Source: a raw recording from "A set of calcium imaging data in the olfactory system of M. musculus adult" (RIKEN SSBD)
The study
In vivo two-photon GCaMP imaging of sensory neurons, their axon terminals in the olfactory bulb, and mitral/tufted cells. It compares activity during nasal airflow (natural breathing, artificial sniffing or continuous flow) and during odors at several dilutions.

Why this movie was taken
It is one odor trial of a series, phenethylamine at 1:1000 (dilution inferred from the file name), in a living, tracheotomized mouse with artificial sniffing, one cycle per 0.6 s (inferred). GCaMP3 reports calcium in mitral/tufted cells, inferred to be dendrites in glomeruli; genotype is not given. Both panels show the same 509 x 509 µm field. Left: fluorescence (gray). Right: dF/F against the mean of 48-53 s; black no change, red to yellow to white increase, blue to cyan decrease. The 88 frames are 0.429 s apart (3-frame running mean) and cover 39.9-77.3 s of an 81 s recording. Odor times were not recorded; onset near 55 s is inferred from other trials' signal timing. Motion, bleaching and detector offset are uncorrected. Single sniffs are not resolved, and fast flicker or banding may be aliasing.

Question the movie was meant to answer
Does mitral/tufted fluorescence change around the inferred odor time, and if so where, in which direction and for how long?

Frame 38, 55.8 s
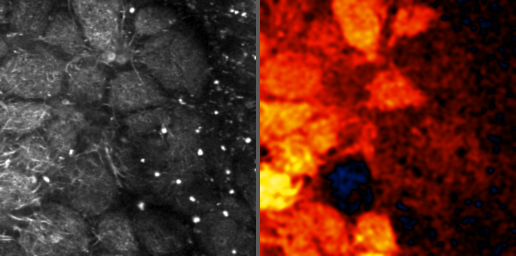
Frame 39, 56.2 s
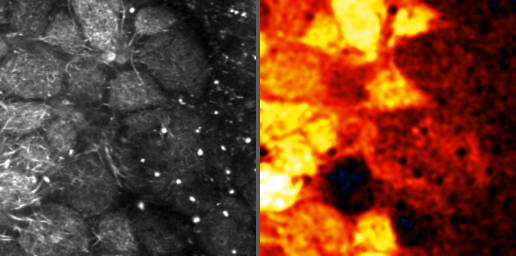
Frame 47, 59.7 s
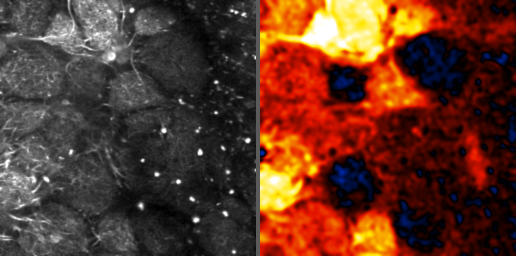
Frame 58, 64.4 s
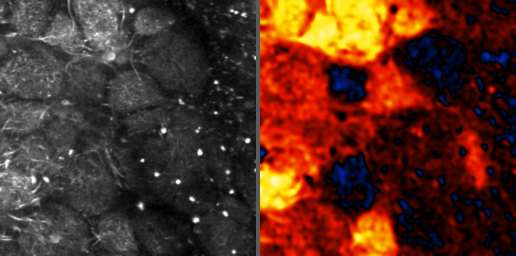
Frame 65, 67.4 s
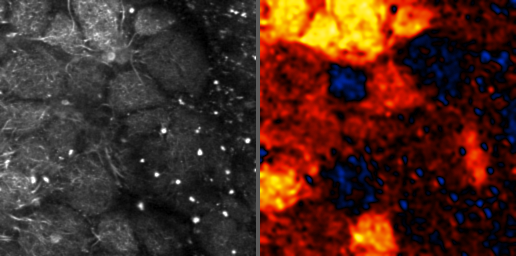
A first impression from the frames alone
Suppression that deepens when the odor ends and outlasts it by at least 9 s. Seen: this glomerulus rises about 20%, falls below rest by about 58 s, reaches about -10% at the offset and about -12% at 77.3 s, with a sharp outline. Inference: if stray or out-of-focus light from active neighbours adds a positive component, true suppression could have begun at odor onset. Both the early rise and the apparent deepening at 67-68 s would then be unmasking. The left-of-top glomerulus also stays excited to the end, so the two could share a cause: persistent lateral inhibition, or odor lingering in the nose that excites one receptor and antagonizes airflow or basal activity at another.

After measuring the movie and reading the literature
Odor silences one glomerulus beyond odor's end
In all three recordings available, from one spot in one mouse's smell center, phenethylamine turned activity down within about 2-3 s and kept it down for at least 9 s after the odor seemed to stop; most of the apparent extra drop at odor end is probably stray light from bright neighbours fading.

The cause of this suppression is untested: sensory terminals, dilutions, no-odor trials and manipulation of neighbours were unavailable. What can be settled is what this one glomerulus does, in three of three trials from one field.

Its fluorescence rises briefly at odor arrival, falls below rest by 58 s, steps down when neighbours switch off near 68 s, and stays down. All 21 frames after 68.5 s lie below three pre-odor standard deviations in every trial, without recovery by 77.3 s. Drift, bleaching and saturation are too small to matter, and a running mean of about 1.3 s cannot create it.

The title claim, that suppression deepens when the odor ends, is not supported as written. Inhibition growing in this glomerulus should carry its outline. Instead the step is larger just outside than inside and weakest at the centre, where suppression is strongest. The outline-locked step is slightly positive in three of three trials, although the trial 9 interval reaches zero. The same measurement finds clear outlined steps in three other glomeruli in all trials, so it could have seen one.

The first reader's alternative, unmasking as surrounding light falls, gains most support but is not proven. A fraction fitted only during the odor plateau predicts 67-136% of the later step in trials 7 and 8, but only 38-64% in trial 9, the main movie. Some true deepening, or a diffuse fall of dendrites, may remain there. Most of the early rise is also shared with the surround, but trial 8 has a small outlined excitation. After correction suppression does not vanish; it becomes larger, so the reader's refutation test is not met. Its depth, roughly -14 to -25% of resting light in the held-out fits, depends on the surround chosen and on an unknown detector offset. The glomerulus's own slow fluctuations collapse during the odor in two of three trials, as expected if ongoing activity stopped.

Why the quiet outlasts odor is open. The left-of-top glomerulus stays excited but nearly halves while suppression is flat; a floor could hide a graded link. Lingering odor at receptors, reduced drive and a persistent quiet state remain possible. The lower compact glomerulus recovers at odor end, so persistence is not a property of the whole field.

Suppressed mitral/tufted glomeruli are known, the nearest opened paper being PMC8059884; odor-inhibited juxtaglomerular cells recover quickly. What is left is the at-least-9-s flat persistence, a modest variation. The source paper could not be read and may plot it.

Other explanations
1. True extra deepening at offset: for, raw step in 3/3 and about half unexplained by the held-out fit in trial 9; against, no outline in 3/3 and weakest at centre. As the main cause about 12%; as a minor part about 30%. A diffuse fall of dendrites crossing the field would look like stray light and is not excluded.
2. All bleaching, drift or defocus: against, sharp outline, stable bright spots, shift at most 0.4 px, similar resting brightness across trials (49.9, 51.5, 52.2), several neighbours back at or above rest; about 2%.
3. Real biphasic response, excitation then inhibition: outline-locked early rise only in trial 8 (1 of 3); but held-out stray light leaves 17-57% of the rise unexplained in trials 8 and 9. Small genuine component about 40%; whole rise below 10%.
4. Lateral inhibition from the left-of-top glomerulus: it stays high to the end, but falls from about 150% to 85% between 68 and 77 s while suppression stays flat; a floor could hide a link. About 30%, untested.
5. Reduced receptor input (lingering odor acting as antagonist or inverse agonist, or less glutamatergic drive): fits the outlasting; terminals not imaged. About 40%, untested.
6. Intrinsic quiet state or long afterhyperpolarisation of mitral cells: long silent periods are published. About 15%, untested.
The lower compact glomerulus recovers at offset and the lower-left one falls below rest only after it, 3/3 trials (32 for the former), so one field-wide inhibitory cause is unlikely.

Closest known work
Nearest: PMC8059884 (opened, passages): mouse mitral/tufted glomeruli, glutamate and calcium imaging; suppressive calcium components in 1.8% of glomerulus-odor pairs under anesthesia and 21% awake, often with reduced glutamate, attributed to less drive. Same: glomerular suppression below rest. Differs: 2-4 s odors, suppression scored to 0.5 s after offset; long outlasting not in the passages read. What is left as new: flat persistence for at least 9 s after a roughly 13 s odor in one glomerulus, partly hidden by surrounding signal.
PMC11908152 (opened, passages): suppressed and excited GCaMP6f glomeruli side by side, awake; suppression correlates with excitation. Differs: scored during odor.
PMC3578271 (opened, passages): odor-inhibited juxtaglomerular cells, continuously active, resumed firing rapidly after odor. Differs: other cell class, fast recovery.
PMC7335155 (opened, passages): antagonism in mouse sensory neurons with mixtures; possible mechanism only.
PMC4254087 (opened, passages): rat mitral cells alternate bursts and silence of about 2 min; lead for a persistent quiet state.
PMC3610170, PMC4219419 (opened, passages): mitral/tufted odor imaging, nothing matching in the passages returned.

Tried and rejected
Bleaching, drift, saturation as the cause. Stray light with no suppression: subtraction makes the negative larger. True deepening as the main cause, though a minor part survives in trial 9. Complete unmasking as proven: not kept, since the held-out test fell short in trial 9. Fluctuation collapse as decisive: support only, 2 of 3 trials. Graded tracking of the left-of-top glomerulus: not seen, floor not excluded. Could processing have produced it? The 3-frame running mean (about 1.3 s) blurs onset and offset by under 1 s but cannot make a state of about 19 s; dF/F and offset scaling change depth, not sign; the excerpt ends at 77.3 s, so recovery time is unknown; spatial blur can spread neighbours' positive signal inward but not make an outlined negative. One run failed on a print format, repeated as a check.

